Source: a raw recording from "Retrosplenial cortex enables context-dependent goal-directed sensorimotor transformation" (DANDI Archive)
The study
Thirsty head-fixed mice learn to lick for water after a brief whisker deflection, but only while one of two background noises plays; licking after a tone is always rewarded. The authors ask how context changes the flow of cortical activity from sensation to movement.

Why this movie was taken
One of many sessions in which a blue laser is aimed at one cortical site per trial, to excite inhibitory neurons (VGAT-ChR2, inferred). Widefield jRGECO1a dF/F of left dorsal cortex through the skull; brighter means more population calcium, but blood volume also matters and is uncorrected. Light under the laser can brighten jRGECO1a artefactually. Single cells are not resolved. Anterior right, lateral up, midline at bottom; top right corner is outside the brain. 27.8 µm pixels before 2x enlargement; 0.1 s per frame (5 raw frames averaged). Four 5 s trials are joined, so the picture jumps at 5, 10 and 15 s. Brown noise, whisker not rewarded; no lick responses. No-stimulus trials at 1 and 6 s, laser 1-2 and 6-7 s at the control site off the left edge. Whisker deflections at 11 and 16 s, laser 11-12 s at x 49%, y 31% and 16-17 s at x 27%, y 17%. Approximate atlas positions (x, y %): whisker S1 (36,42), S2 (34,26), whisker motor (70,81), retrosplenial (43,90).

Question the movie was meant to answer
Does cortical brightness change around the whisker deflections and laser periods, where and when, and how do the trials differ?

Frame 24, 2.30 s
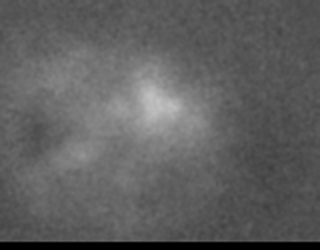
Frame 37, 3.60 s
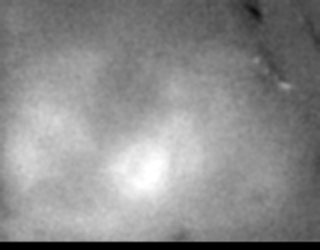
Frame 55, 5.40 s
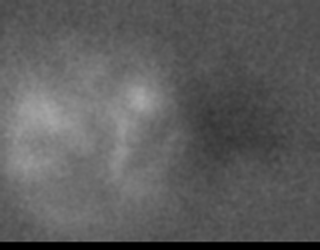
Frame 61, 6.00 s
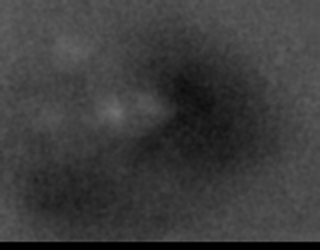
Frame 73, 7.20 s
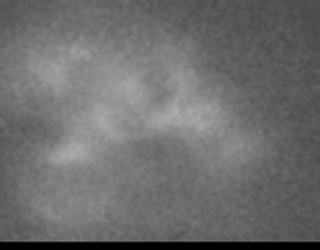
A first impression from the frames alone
An oblique posterior streak appears 0.2-0.3 s after three of four laser offsets, and at one site also during the light. Seen: a short streak of similar tilt is present at 2.3, 7.2-7.3 and 17.2 s, just after the light ended. At 16.4 s a focus at almost the same place as the 17.2 s streak is present with the laser on. It cannot be separated from the global burst at 12.3 s. The streak sits further posterior in the last trial than after the control laser. Established: visual cortex has ON and OFF responses and is retinotopic. Inference: the mouse may see the laser go on and off, with the streak's place depending on the spot's apparent position. This is more specific than a general burst after light.

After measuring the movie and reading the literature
Posterior cortex streak after laser or whisker onset
In two mice a small slanted bright patch in posterior cortex lights up within 0.3 s of silencing-laser onset, but in 5 of 6 trials where a whisker was moved at the same moment and only 3 of 9 where the laser came alone, so seeing the laser is one possible cause and whisker touch another.

The first reader saw a slanted streak in posterior cortex after three of four laser offsets and suggested the mouse sees the light. What causes it could not be tested here: there was no eye shield, masking light, visual map, or whisker trial without laser or licking.

The streak is real. In the main movie it is clear at 7.1-7.3, 16.1-16.5 and 17.2-17.4 s, with contrast of 1.0-1.9 % dF/F against noise of 0.14 %. At 2.3 s it is weak and differently shaped, and at 12.3 s it is absent. So two of four offsets are clear.

Over 16 laser trials from two mice, it is more reliably tied to onset than offset. It reaches its trial's top tenth within 0.1-0.3 s of onset in 8 of 16 trials, one of which is not a clear streak (p=0.002; excluding the main movie p=0.013). Offset is significant over all 16 (p=0.004), but not in the second mouse and, outside the main movie, only by one of two measures (0.059 filter, 0.008 template).

The decisive caveat came from splitting trials by stimulus. A whisker was deflected at the same moment as laser onset in 6 trials, and 5 showed the streak. With laser alone, only 3 of 9 did (filter p=0.23, template p=0.03). Whisker against no stimulus is not itself significant (p=0.11-0.14). The same mouse, without any laser, showed a similar shape after a whisker deflection with licking, and none at two catch times. Whisker input or movement may therefore explain much of the onset effect.

Three laser-alone onsets remain, all with the beam aimed off the brain, and outside the main movie the template test supports laser-alone onsets (p=0.004, n=7). The patch rose absolutely in two and fell less than its surround in one. A visual response is plausible: by the 1-mm laser grid it lies in or beside primary visual cortex, and blue light drives visual cortex in opsin-free mice at 122-142 ms (PMC11543908). I give this 45% for onset. At offset, the whole posterior cortex rises, so rebound from inhibition competes equally or better.

The claim that the streak follows the laser target fails as evidence: in this mouse the lateral-target trials were whisker trials and the control-site trials were not.

Averaging and baseline subtraction could blur timing or sharpen edges, but not create a time-locked patch. Four-trial excerpts may be unrepresentative, and windows were chosen after seeing the claim. I found no description in the source paper's text, but its figures were unavailable. What remains is a possible small instance of a published effect, worth testing on no-stimulus trials across full sessions.

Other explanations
(1) Whisker-evoked or movement-evoked posterior response at onset: for, 5/6 (filter) or 6/6 (template) against 3/9, and a similar shape in the no-laser movie after whisker deflection; against, it cannot explain the 3 laser-alone hits, the no-laser case is later (0.4 s) and mixed with licking, and whisker vs none is p=0.11-0.14. About 35% as main cause of the onset excess; it may add to a visual response. (2) Edge of a suppressed zone: for, neighbouring cortex darkens and 1 of the 3 laser-alone hits fell absolutely; against, 2 rose, and across 16 trials the score is not larger with more posterior suppression (r=+0.44 with brightness change). About 15%. (3) Release or rebound after inhibition, offset only: broad posterior rise of 1-6 %, V1 rebound known (PMC12369306). About 45% for offset. (4) Chance coincidence of a recurring spontaneous pattern: such shapes occur at main 9.1, 14.5 s and without laser (13% of 0.3 s windows at score 0.6, 3% at 0.8, versus 44% at onset). Unlikely for onset overall, not excluded for laser-alone onsets or for offset outside this mouse (about 20%). (5) Sound of galvo or shutter, or startle: not testable, about 10%. (6) Direct light artefact: it lies away from the spot, below 5%. (7) Vessel or motion edge: below 5%. These overlap and do not sum to 100.

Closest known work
Nearest: PMC11543908 (opened): 473/594/637 nm fibre light in opsin-free mice activates contralateral visual cortex at 88-142 ms; 20 lux ambient light largely prevents it for blue. Same: blue light and similar latency. Differs: implanted fibre, darkness, Neuropixels units; no spatial map or offset response in the passages I read. PMC4686123 (opened): optogenetic light activates the retina and alters visual behaviour; no cortical imaging. PMC12369306 (opened): V1 rebound after interneuron photostimulation under anaesthesia; the offset rival. Not opened, abstracts only: PMC12857275, PMC9241931. Left as new: only a small mapped patch in a transcranial silencing dataset that may be an instance of this known effect.

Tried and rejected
My first draft said whisker input could not explain the onset streak; splitting the trials showed it may explain much of it, and I withdraw that. Target-following position: fully confounded with whisker stimulus; event-level p=0.03 treats repeats within a trial as independent, trial-level 0.1-0.2. Global brightness as cause: score vs posterior mean r=0.02-0.53, vs its rate of change -0.19 to 0.01. DISPLAY AND PROCESSING: repeated frames none; subtracting each pixel's 25th percentile adds a fixed pattern, which cannot by itself create a time-locked streak, and before-after differences show it; 0.1 s averaging blurs latency to one frame; black clipping 1-3% in jRGECO1a movies, mainly padding, could sharpen an edge beside very dark cortex; trial joins are at 5, 10, 15 s, away from laser events; excerpts of 4 trials per session could be unrepresentative. No haemodynamic correction. Windows, region and template came after seeing the claim; p values are uncorrected, and the template is from main 16.2 s (a whisker trial).

